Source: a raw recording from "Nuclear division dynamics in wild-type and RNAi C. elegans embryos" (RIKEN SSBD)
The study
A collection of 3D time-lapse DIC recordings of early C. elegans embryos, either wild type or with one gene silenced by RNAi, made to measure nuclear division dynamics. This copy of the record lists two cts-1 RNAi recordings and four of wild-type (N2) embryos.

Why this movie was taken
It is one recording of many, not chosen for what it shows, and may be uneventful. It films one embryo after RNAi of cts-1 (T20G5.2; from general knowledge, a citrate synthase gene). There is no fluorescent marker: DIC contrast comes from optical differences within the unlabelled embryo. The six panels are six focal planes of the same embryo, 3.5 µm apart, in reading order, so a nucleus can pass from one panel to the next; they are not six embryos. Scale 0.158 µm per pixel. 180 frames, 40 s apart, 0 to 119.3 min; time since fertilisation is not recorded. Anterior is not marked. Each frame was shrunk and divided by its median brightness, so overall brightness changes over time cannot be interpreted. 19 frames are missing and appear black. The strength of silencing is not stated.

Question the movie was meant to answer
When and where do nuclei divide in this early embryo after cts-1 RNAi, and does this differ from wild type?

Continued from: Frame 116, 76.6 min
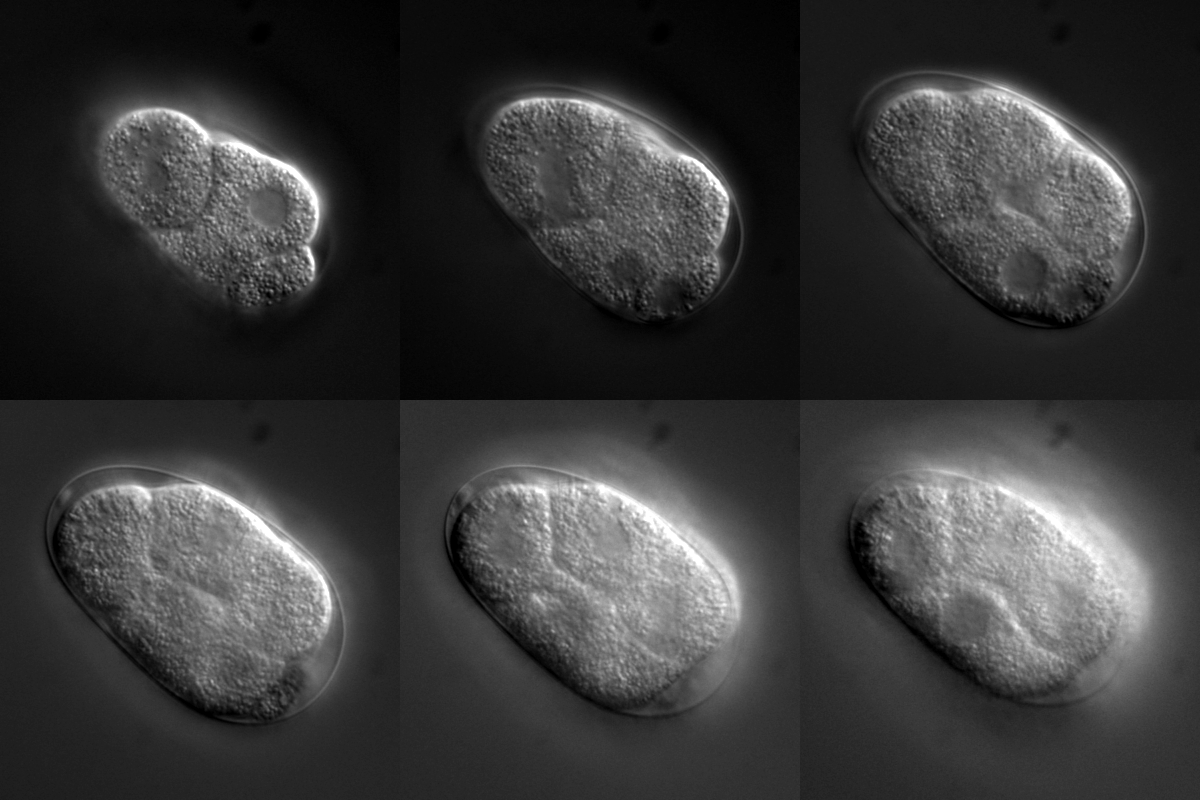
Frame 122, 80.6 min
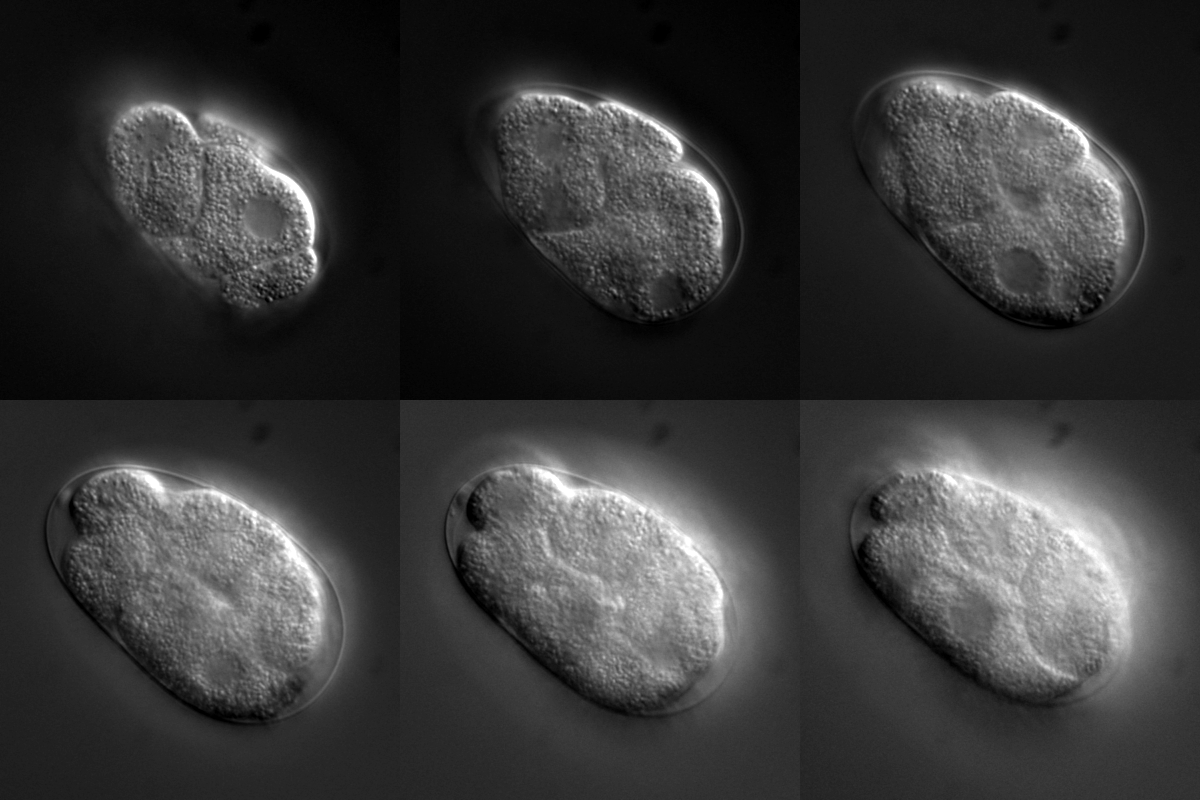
The AB descendants have progressed from mitotic entry to cytokinesis, so the embryo is moving from eight toward twelve cells. The deep anterior cell, probably ABal, begins to indent on its anterior side around 79.3 min; by 80.6 min a deep notch separates a small dorsal lobe from a larger ventral one. A new dorsal lobe also bulges out in front of C, probably from ABpr or ABar. ABpl changes from a near-circle to an elongated cell, oblique to the embryo's long axis, with a clear patch toward each end. This fits late anaphase or telophase, but no furrow is definite there. Neither lobe is shown to be fully cut off yet.

E, C and P3 keep round, intact nuclei. MS's deep nucleus also stays clear and unchanged in size, so MS shows no sign of dividing yet.

From the collapse of ABpl's nuclear clearing to the main cleavage movement takes about 4 min. The same step took 1–2 min in AB and about 3 min in ABa and ABp, and about 1–1.5 min in wild-type ABa. Mitosis thus seems to be lengthening along with interphase, as a general shortage of energy or a low temperature would predict, although interphase accounts for most of the added time.

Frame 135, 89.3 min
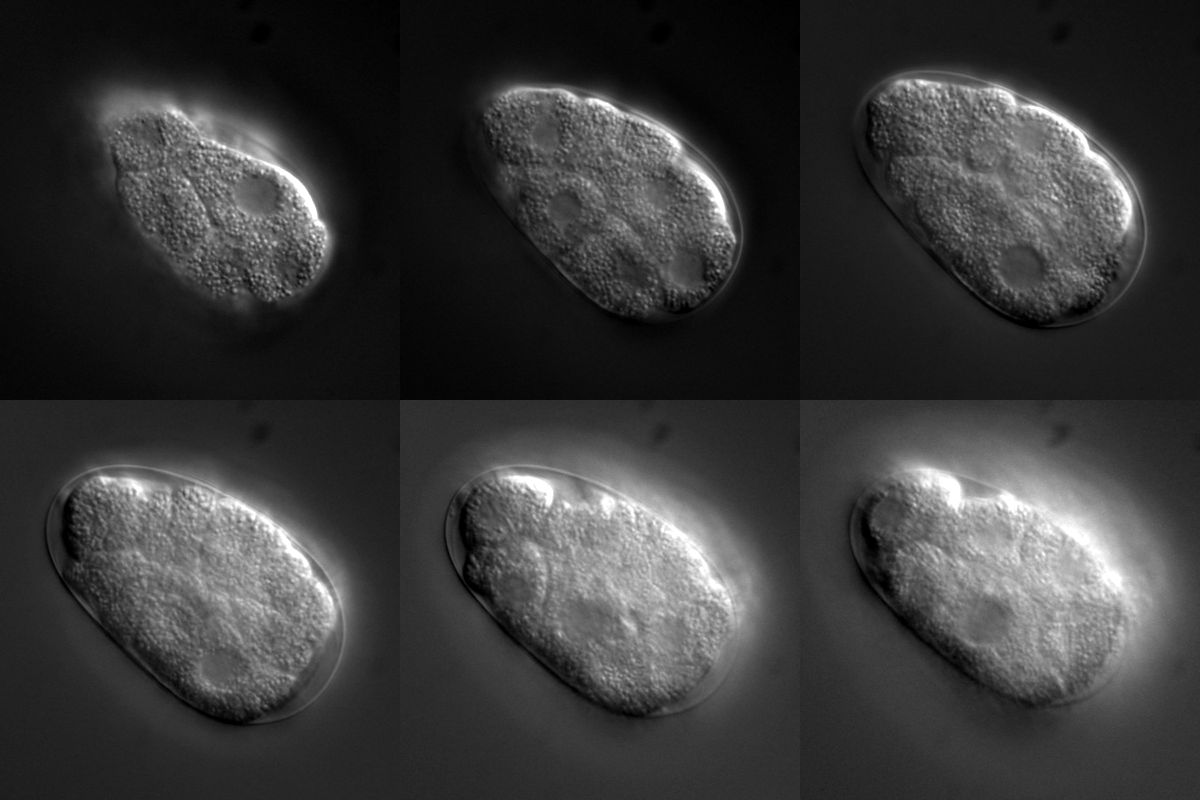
The AB descendants have finished cytokinesis and returned to interphase, probably bringing the embryo to 12 cells. ABpl splits first into two lobes by 82.0 min, with a boundary continuous in the upper plane by 83.3 min. Round nuclei then clear in both daughters by 85–87 min, probably as envelopes re-form and import protein. The deep anterior and dorsal cells also separate and show nuclei by 89.3 min, although not every AB daughter can be counted.

The anterior notch shallows in the middle planes and the upper dorsal outline smooths, as expected when cortical tension falls and adhesion spreads contacts after division. A cleft persists deeper.

E, C, MS and P3 keep intact nuclei, and E's now reaches a higher plane. MS and E thus trail AB breakdown by at least 12 min, against 6–8 min for EMS behind AB. Lineage cycles diverge in wild type too, but this round of AB cleavage comes about 33 min after the last, when wild-type embryos need 14–15 min. The gap between lineages is therefore being stretched by an embryo that is slow overall, rather than clearly by a delay peculiar to MS and E.

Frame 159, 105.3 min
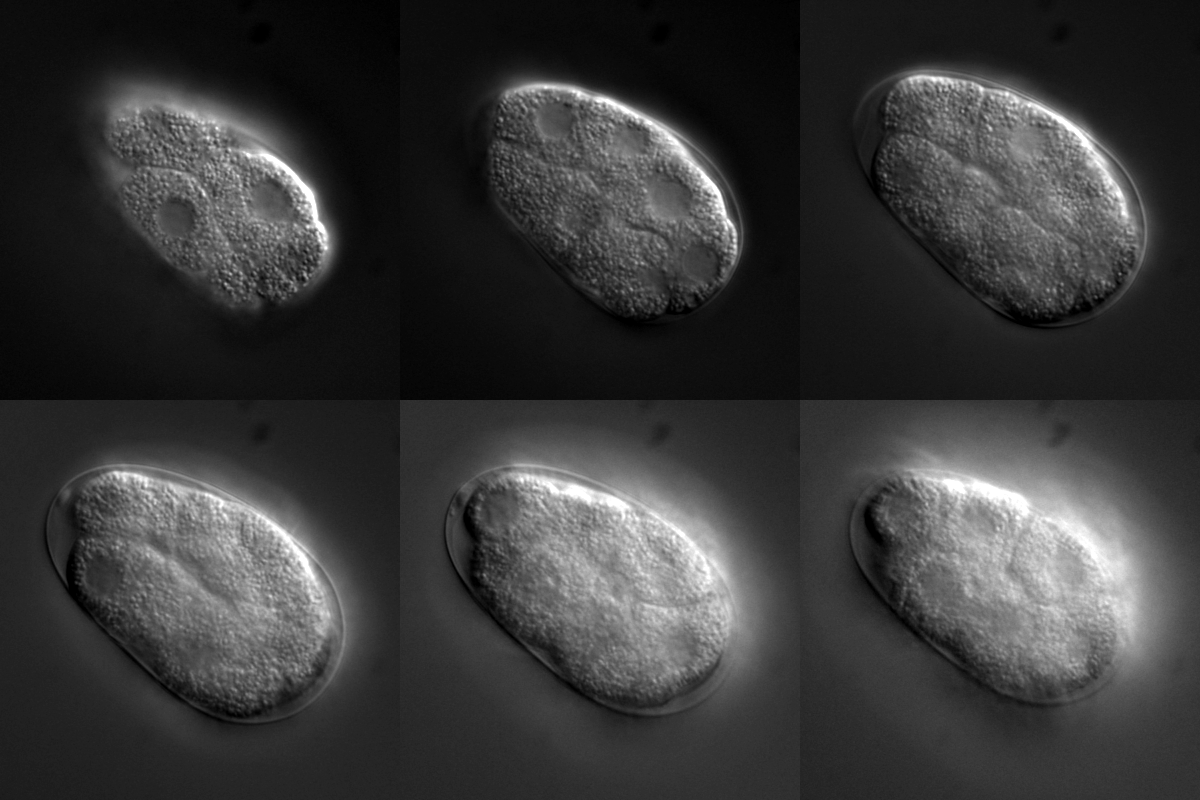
MS and E are finally entering mitosis, MS probably first, while the AB cells stay in interphase. MS's large deep nucleus is distinct at 92.0 min, becomes an elongated, ill-defined clearing by about 95–100 min and is lost after about 103 min, consistent with envelope breakdown and spindle assembly. E rounds up on the ventral-posterior side, and its nucleus disappears between about 102 and 105 min. Neither cell shows a definite furrow.

The AB descendants close the deep anterior notch by about 92 min and press into straighter contacts, probably through adhesion after cytokinesis. ABpl's ventral daughter enlarges its nucleus and rounds, but its envelope remains intact, as does P3's.

MS and E thus trail AB breakdown by roughly 20–30 min, about 40–50 min after EMS cleaved. From general knowledge, wild-type MS and E follow AB within several minutes, so these lineages share the slowing already seen in AB. Limited mitochondrial metabolism after cts-1 RNAi could explain it, but temperature, imaging stress or general sickness could too. Division order still looks normal.

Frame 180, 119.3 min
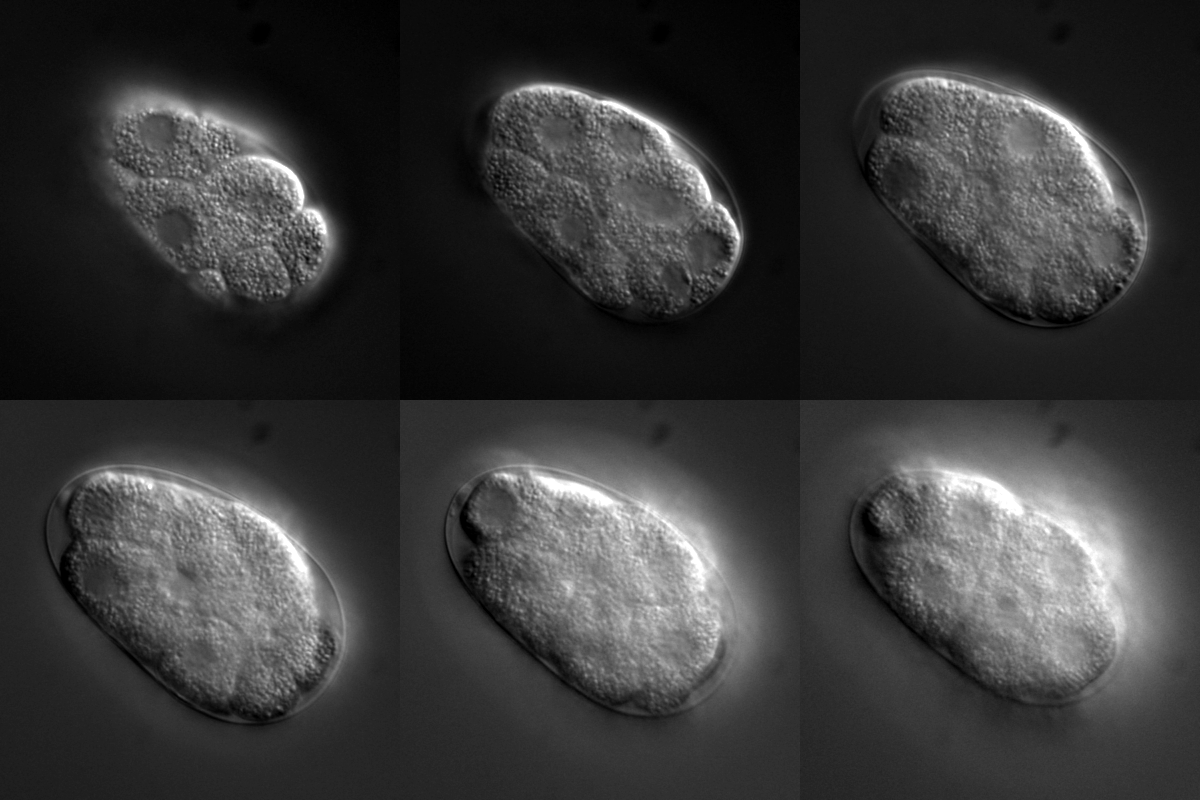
E has divided and MS probably has too, while C is now approaching or entering mitosis ahead of the AB cells. From 107.3 min a deepening notch isolates a rounded cell at the ventral-posterior end, probably Ep. It gains a clear nucleus by 114.6 min and then flattens, as expected on leaving mitosis. The small lobe in front of it is probably part of Ea, with its nucleus deeper. A rounded deeper cell and new boundaries by 110 min fit MS cleavage, but its daughters cannot be identified confidently, so about 14 cells is an estimate.

From 114.6 min C bulges dorsally, deepening its cleft with P3, and its nuclear clearing enlarges, lengthens and softens, consistent with prophase or early envelope breakdown. No furrow is visible. P3 keeps its nucleus.

The clearly visible AB nuclei remain intact over 40 min after their previous breakdown, longer than the preceding 29–34 min. In wild-type embryos the next AB cleavage follows after only 17–19 min, and two further rounds of division are visible before their recordings end. This embryo is thus far behind wild type with its division order intact. A second cts-1 RNAi embryo took about 24 min for the same round and also kept dividing, so the severity here cannot be put down to cts-1 alone.

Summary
This embryo builds its early lineages by coupling cell-cycle timing to cortical polarity, spindle placement and contractility; no molecules are labelled here. Paired pronuclei centred by about 2 min, their envelopes probably broke down by 4.7 min, and an unequal cleavage had separated AB from P1 by 10.0 min. AB furrowed at 25.3 min and P1 at about 28.7 min, giving four cells by 30.0 min. ABa and ABp entered mitosis at about 43–45 min and cleaved left from right around 48–49 min. EMS followed, separating MS and E by 56.7 min, and P2 furrowed at 62.0 min, giving eight cells by 64.6 min. The AB descendants entered mitosis at about 74–77 min and cleaved at about 79–83 min, making probably 12 cells by 89 min. MS entered at about 95–103 min and E at 102–105 min. E, and probably MS, had divided by 110 min, while C looked close to mitosis at 119.3 min. Between divisions, cells rounded, flattened and slid past one another in the eggshell.

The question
Largely answered for timing, not for cause. The movie times and places divisions well to eight cells: AB at 21–25 min, P1 at 26–29, ABa/ABp at 43–49, EMS at 51–57 and P2 at 58–62. Later events are less certain because cells overlap in depth and some frames are missing. AB cells led, and the visible asymmetries and axes looked normal, including at 25.3 and 62.0 min. The pace did not. Successive AB-lineage cleavages came 18, 23 and 33 min apart, then none for over 39 min. In the four wild-type recordings the same intervals were about 12–14, 14–15, 14–15 and 17–19 min. The other cts-1 RNAi embryo took about 15, 15–17, 17–19 and 24 min. Both RNAi embryos are slower than wild type, but by very different amounts. With two RNAi embryos, and silencing strength and temperature unknown, a specific cts-1 effect is suggested rather than established.

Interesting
1. Slowing starts with the second division and grows each round, from about 1.3 times the wild-type interval to over twice. Mitosis seems to lengthen too: from loss of the nuclear clearing to cleavage takes 1–2 min in AB, about 3 min in ABa/ABp and about 4 min in ABpl, against 1–1.5 min in wild-type ABa. Maternal citrate synthase or metabolic reserves may run down, or this embryo may be cold or stressed. Sure of the slowing, less of the mitotic part, unsure of cause. Test with temperature-matched replicates, ATP reporters and an RNAi-resistant cts-1 rescue.

2. EMS domes into ABp at 33–35 min, flattens by 38 min, then ABp bulges into EMS at 41.3 min, all with nuclei intact. Relative cortical tension may reverse before visible mitosis. The shapes are clear; tension is inferred. Test with myosin imaging and laser ablation of contacts.

3. The left–right AB skew at 47–49 min appears to have normal handedness, so chiral cortical flow may tolerate this knockdown and the slow pace. Fairly sure of the skew, less of handedness, which assumes plane order. Test by measuring cortical flow and confirming knockdown.

